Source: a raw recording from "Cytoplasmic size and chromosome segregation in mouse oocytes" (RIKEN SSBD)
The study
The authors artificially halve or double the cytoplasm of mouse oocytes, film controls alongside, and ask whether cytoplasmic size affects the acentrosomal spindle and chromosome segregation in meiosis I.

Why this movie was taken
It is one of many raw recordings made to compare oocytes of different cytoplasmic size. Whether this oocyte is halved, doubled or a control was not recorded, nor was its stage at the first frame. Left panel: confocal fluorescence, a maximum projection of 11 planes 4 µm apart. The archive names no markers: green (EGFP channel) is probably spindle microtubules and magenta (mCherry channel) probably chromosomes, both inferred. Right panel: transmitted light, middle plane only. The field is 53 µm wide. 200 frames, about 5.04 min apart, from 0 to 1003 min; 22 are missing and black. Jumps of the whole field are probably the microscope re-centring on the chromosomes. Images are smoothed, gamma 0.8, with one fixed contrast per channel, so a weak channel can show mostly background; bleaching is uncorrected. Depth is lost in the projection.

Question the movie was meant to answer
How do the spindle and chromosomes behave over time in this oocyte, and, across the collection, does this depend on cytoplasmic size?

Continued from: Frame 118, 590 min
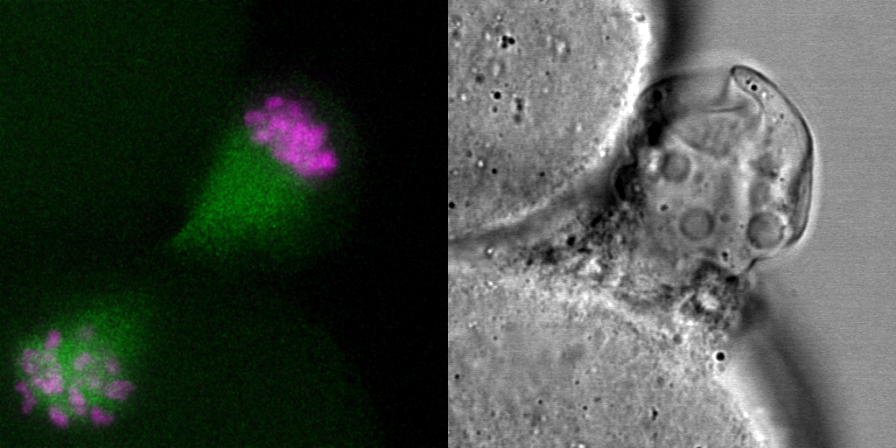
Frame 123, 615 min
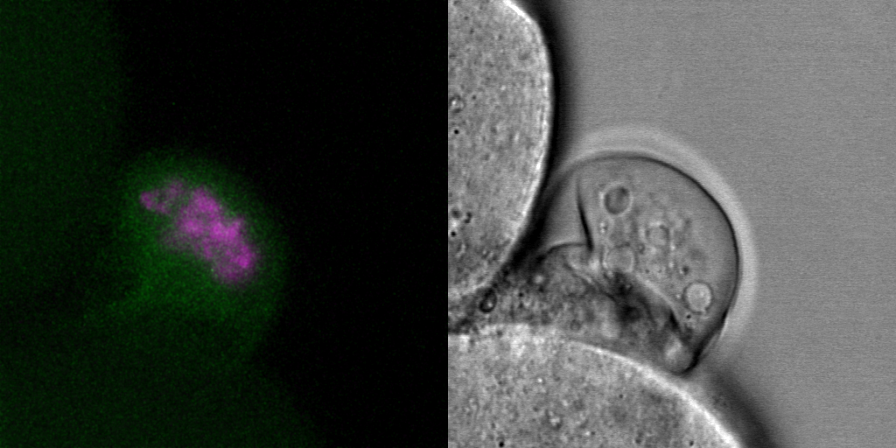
The oocyte quickly builds a new spindle around its retained chromosomes, probably the meiosis II spindle, while the polar body loses the tapered cone of microtubules left from division. By 600 min dense, bright microtubules run among the retained dyads. By 605 min most of these lie in a rough transverse band, with a blunt spindle half reaching about 11 µm toward the polar body. This fits CDK1 rising again without an interphase, and suggests the earlier dismantling was reorganisation in this half. Metaphase II is unproven, since the other half is cut off and tilt could mimic alignment.

The field then follows the polar set, so the oocyte's spindle is lost from view by 615 min, not disassembled. In the polar body, the brightest part of the microtubule cone fades by about a third and its tip is lost, but signal stays concentrated around the chromosomes, so some microtubules or tubulin probably redistribute there rather than simply being lost. Its chromosomes spread from about 12 to 16 µm and blur, perhaps loosening or decondensing, although depth may contribute.

The polar body's outer surface rounds, while its base stays folded. The oocyte's rim now looks continuous beneath it in this plane, favouring separation, but a thin bridge elsewhere remains possible.

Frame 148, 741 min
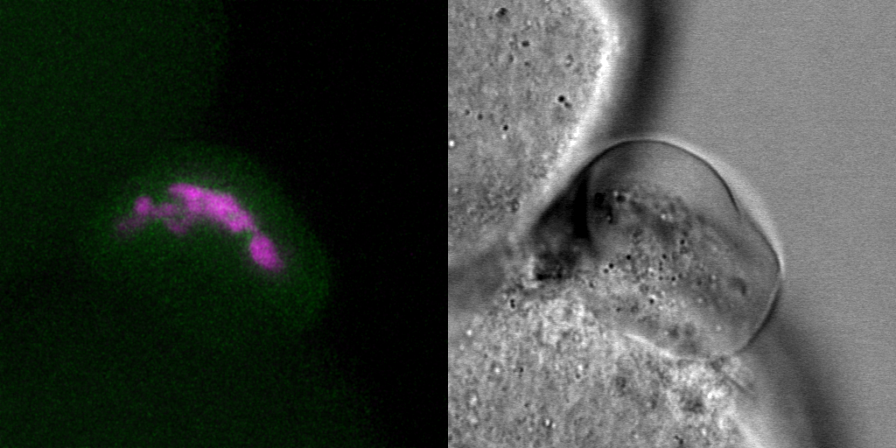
The polar body keeps its chromosomes condensed and gathers microtubule signal along them, but builds no visible bipolar spindle, unlike the oocyte's rapid reassembly. By 655 min its chromatin has become a curved sheet following the outer surface, about 23 µm along the arc by 741 min and roughly 3 µm thick through the middle. One compact clump remains nearly detached at one end, and no round nucleus appears. These sharper outlines weaken the earlier suggestion of decondensation; the broad mass at 615 min may have been partly an oblique view.

The probable microtubule signal does not fade away. The broad haze of 630 min condenses into a curved band lying on the chromatin, clear by about 655–675 min and still there at 741 min, nearly three times as bright as neighbouring oocyte cytoplasm and streaky in places. Its persistence suggests that the polar body still supports some microtubule assembly or tubulin binding around its chromosomes, but does not sort it into two poles.

The polar body stays folded through 675 min, then a smooth, granule-free dome about 7 µm deep rounds up. The chromatin and its microtubule band roughly follow the dome's inner border, so a chromatin-induced actin cap is possible, as is simple obstruction by the band, a bleb or a shift in focus. The larger vesicles become harder to see. The oocyte's own spindle remains out of view, so its meiosis II progress is unknown.

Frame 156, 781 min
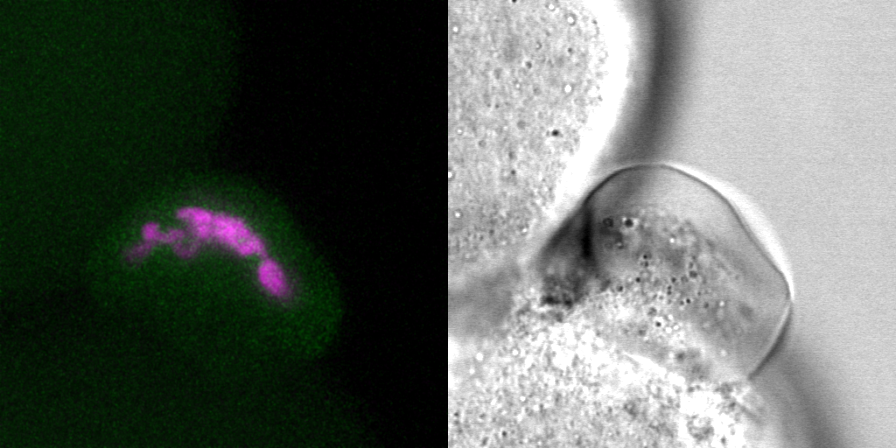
The polar body has settled into a nearly static state: its chromosomes stay condensed with a band of microtubule signal along them, and it still builds no bipolar spindle. The chromatin keeps its curved, lumpy shape, about 23 µm along the arc, with the compact clump still barely joined at one end. Its small changes between frames are no larger than expected from slight tilt or focus. The microtubule band keeps its place on the chromatin and stays roughly two and a half times as bright as neighbouring oocyte cytoplasm. With condensed chromatin and no round nucleus, the polar body appears to be neither entering interphase nor dividing. It probably retains some M-phase activity and can hold microtubules near its chromosomes, but cannot organise two poles; this movie cannot identify what is missing.

The granule-free dome persists at about 6–7 µm deep, and its border still follows the chromatin. In other cells, blebs usually retract within minutes, so a simple transient bleb now looks less likely. A stable actin-rich cap that excludes organelles fits better, but actin is unlabelled. One flank flattens slightly, perhaps through a small change in membrane tension or viewing plane. The oocyte's own spindle remains out of view.

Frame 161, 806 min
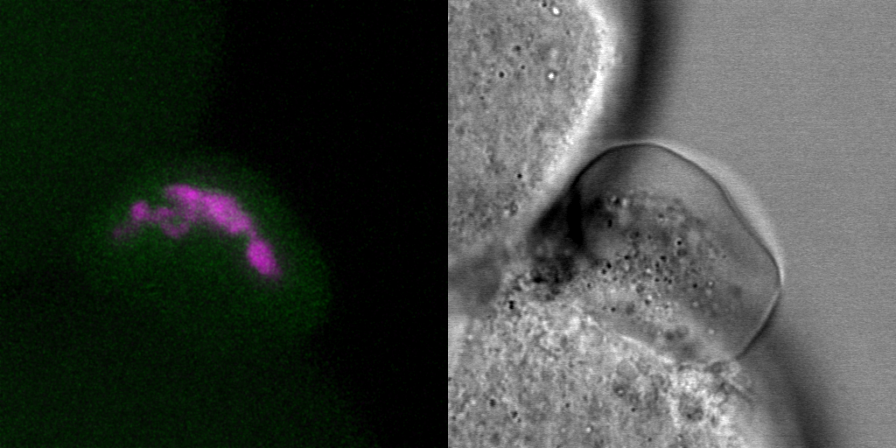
The polar body hardly changes over these 25 minutes. Its chromosomes remain a condensed, lumpy arc about 23 µm long with the compact clump still barely attached, the microtubule band still lies along them, and no bipolar spindle or round nucleus appears. About five hours after anaphase, this fits a stable M-phase-like state. However, neither condensation nor a faint band proves that CDK1 is active: a polar body that has lost the capacity to progress, or is slowly degenerating, could look similar, although its chromatin has not fragmented and its surface has not begun to bleb.

Small granules shift and come in and out of focus beneath the granule-free dome, but none clearly crosses its border, and the dome stays about 6 µm deep. This persistent exclusion favours a structural barrier, probably cortical actin, over a passing bleb. The outer flank has not flattened further, so the earlier change was minor.

The oocyte's spindle remains out of view. A smooth, thin-walled body with faint, diffuse microtubule signal and no visible chromosomes edges into the field between the cells at 801 min; its sharp rim suggests another small cell, not the second spindle.

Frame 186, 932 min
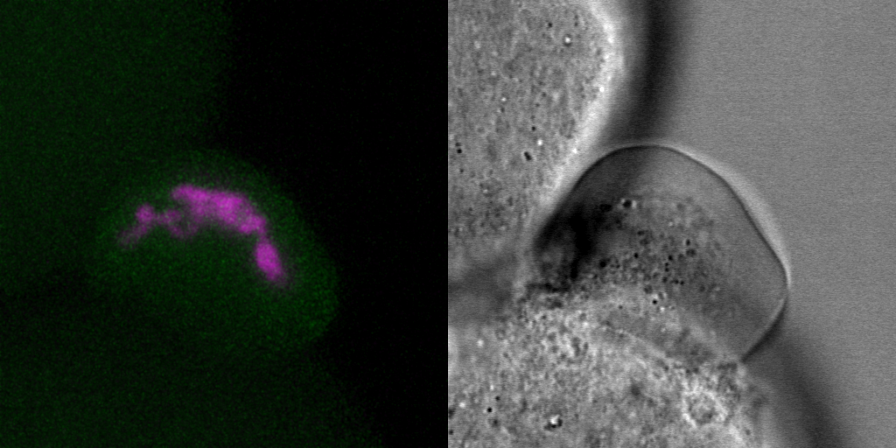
The polar body holds its condensed chromosomes without a bipolar spindle for another two hours, now about seven hours after anaphase, but its microtubule band is slowly being lost. Its chromatin keeps the same lumpy arc, about 23 µm long, with the compact clump still joined by a narrow neck. The microtubule signal on the chromatin falls from about 2.5 to 2.0 times that of neighbouring oocyte cytoplasm, while the rest of the polar body keeps its level. Because the reference cytoplasm holds steady, bleaching alone does not explain this; gradual depolymerisation is likelier, perhaps as M-phase activity or energy supply runs down. No fragmentation or surface blebbing appears, which makes rapid degeneration less likely.

The granule-free dome stays about 6 µm deep while granules beneath it rearrange, so the exclusion is long-lived and probably maintained by cortical actin.

The polar body's surface also changes modestly. A crease on the flank facing the adjacent cytoplasm reaches the rim at 806 min, then gradually withdraws from it, leaving a smoother outline by about 867–892 min. The slack membrane may be unfolding slowly, but the boundary at the base also blurs, so a slight tilt or focus change could contribute. The oocyte's meiosis II spindle remains out of view.

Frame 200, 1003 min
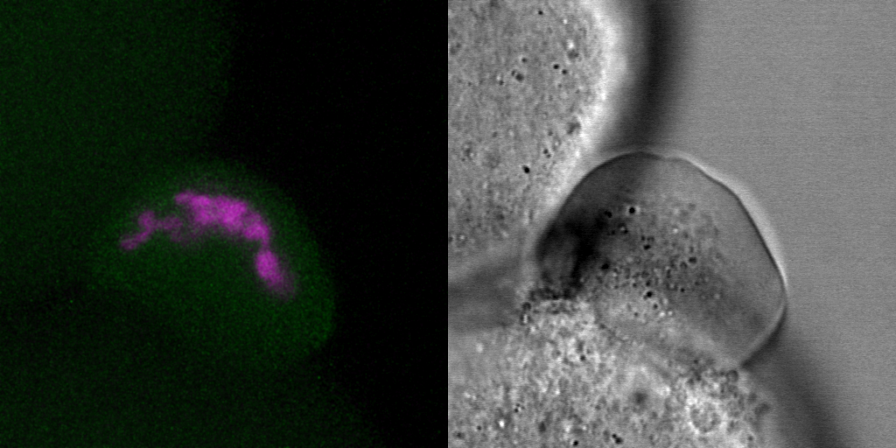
The polar body ends the movie undivided, more than eight hours after anaphase began. Its condensed chromatin keeps the same roughly 23 µm arc, with the terminal clump still attached and still no bipolar spindle or round nucleus. The microtubule band on it keeps fading, from about 2.0 to 1.8 times the level of neighbouring oocyte cytoplasm, and is barely distinct from the surrounding haze. Chromosome condensation therefore outlasts most of the microtubule assembly around it, and any M-phase activity that remains has not produced visible division.

The granule-free dome remains about 6 µm deep, but its outer surface goes from smoothly convex to slightly rippled at 993 and 1003 min. A small local loss of cortical tension is possible, as is a change in focus; it does not look like blebbing or fragmentation. Granules in the adjacent cytoplasm keep changing position, consistent with continuing cytoplasmic movement, though focus changes contribute.

Overall, this oocyte took about 8 hours from envelope breakdown to homologue separation, aligned imperfectly, and showed no obvious anaphase laggard. With its size class unknown and its second spindle out of view, it cannot by itself show a cytoplasmic-size effect or confirm metaphase II.

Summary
The oocyte starts in prophase I arrest with an intact germinal vesicle (0 min) and loses its envelope between 10 and 15 min, presumably as CDK1 activity rises. Patches of microtubule signal, probably acentriolar organising centres, sit around the nucleus from the start, follow the chromatin inward and merge among the chromosomes by 35 min. They form a ball by 66 min and a bipolar spindle about 30 µm long by 91–101 min, before the chromosomes align. The bivalents congress mainly between 161 and 202 min, while the spindle becomes shorter and stouter. Their plate is tightest at 318–323 min. Later spreading, as at 393 min, is probably largely spindle tilt.

Homologues begin to separate between 484 and 499 min, as expected from APC/C and separase activity, and a bulge has risen from the cortex by 504 min. The central spindle arches and narrows at the furrow (539–580 min), and its microtubule link breaks by 585 min. The retained chromosomes are in a new, probably meiosis II, spindle by 600–605 min. The field then follows the polar body, which keeps condensed chromatin without a bipolar spindle from 615 to 1003 min. A band of microtubule signal forms along this chromatin by about 655–675 min and fades after about 740 min. Abscission is not resolved, and metaphase II is not shown.

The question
The movie answers the question partly. Its first half clearly shows spindle and chromosome behaviour in this oocyte: bipolarity precedes alignment (101–202 min), alignment is slow, reaching a compact plate only at 318–323 min, and homologues separate by 499 min, about 8 hours after envelope breakdown. No obvious lagging chromosome is seen at 504–529 min, but the projection prevents a count, so correct segregation is unproven. Tilt limits late alignment and length measurements. After 605 min the oocyte's own spindle is out of view.

The movie cannot show whether cytoplasmic size matters: this oocyte's size class is unknown, and the notes make no comparison between size classes. The imperfect plate cannot be attributed to cytoplasmic volume.

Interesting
First, the oocyte rebuilds a spindle within about 20 min of the link breaking, whereas the polar body keeps condensed chromatin with only a microtubule band along it, which is nearly three times as bright as neighbouring oocyte cytoplasm at 741 min and 1.8 times at 1003 min. The polar body can probably assemble or hold microtubules near chromatin but not organise two poles. Another oocyte in this collection also has a bright, slowly fading band along its polar body chromosomes, so the pattern may be common. The difference is fairly certain, its cause unknown. A CDK1 sensor, tubulin staining and injected oocyte cytoplasm could test this.

Second, a granule-free dome follows the polar body's chromatin after about 675 min and lasts to 1003 min. Chromatin-derived Ran-GTP may maintain an actin cap, or the chromatin and microtubule band may block granules. I am moderately confident in the dome, less in the mechanism. Live actin imaging, dominant-negative Ran and Arp2/3 inhibition could test it.

Third, the cortex is smooth at 499 min, yet one chromosome set lies in a bulge at 504 min and both seem to raise protrusions by 524 min as the central spindle arches. This suggests that protrusion follows anaphase onset, as in other mouse oocytes (PMC6168559), and that asymmetry was settled late. Confidence is low to moderate, because rolling and focus interfere; no zona pellucida is visible to hold the oocyte and polar body in place. Whole-oocyte three-dimensional imaging of membrane and actin, across size classes, could test it.

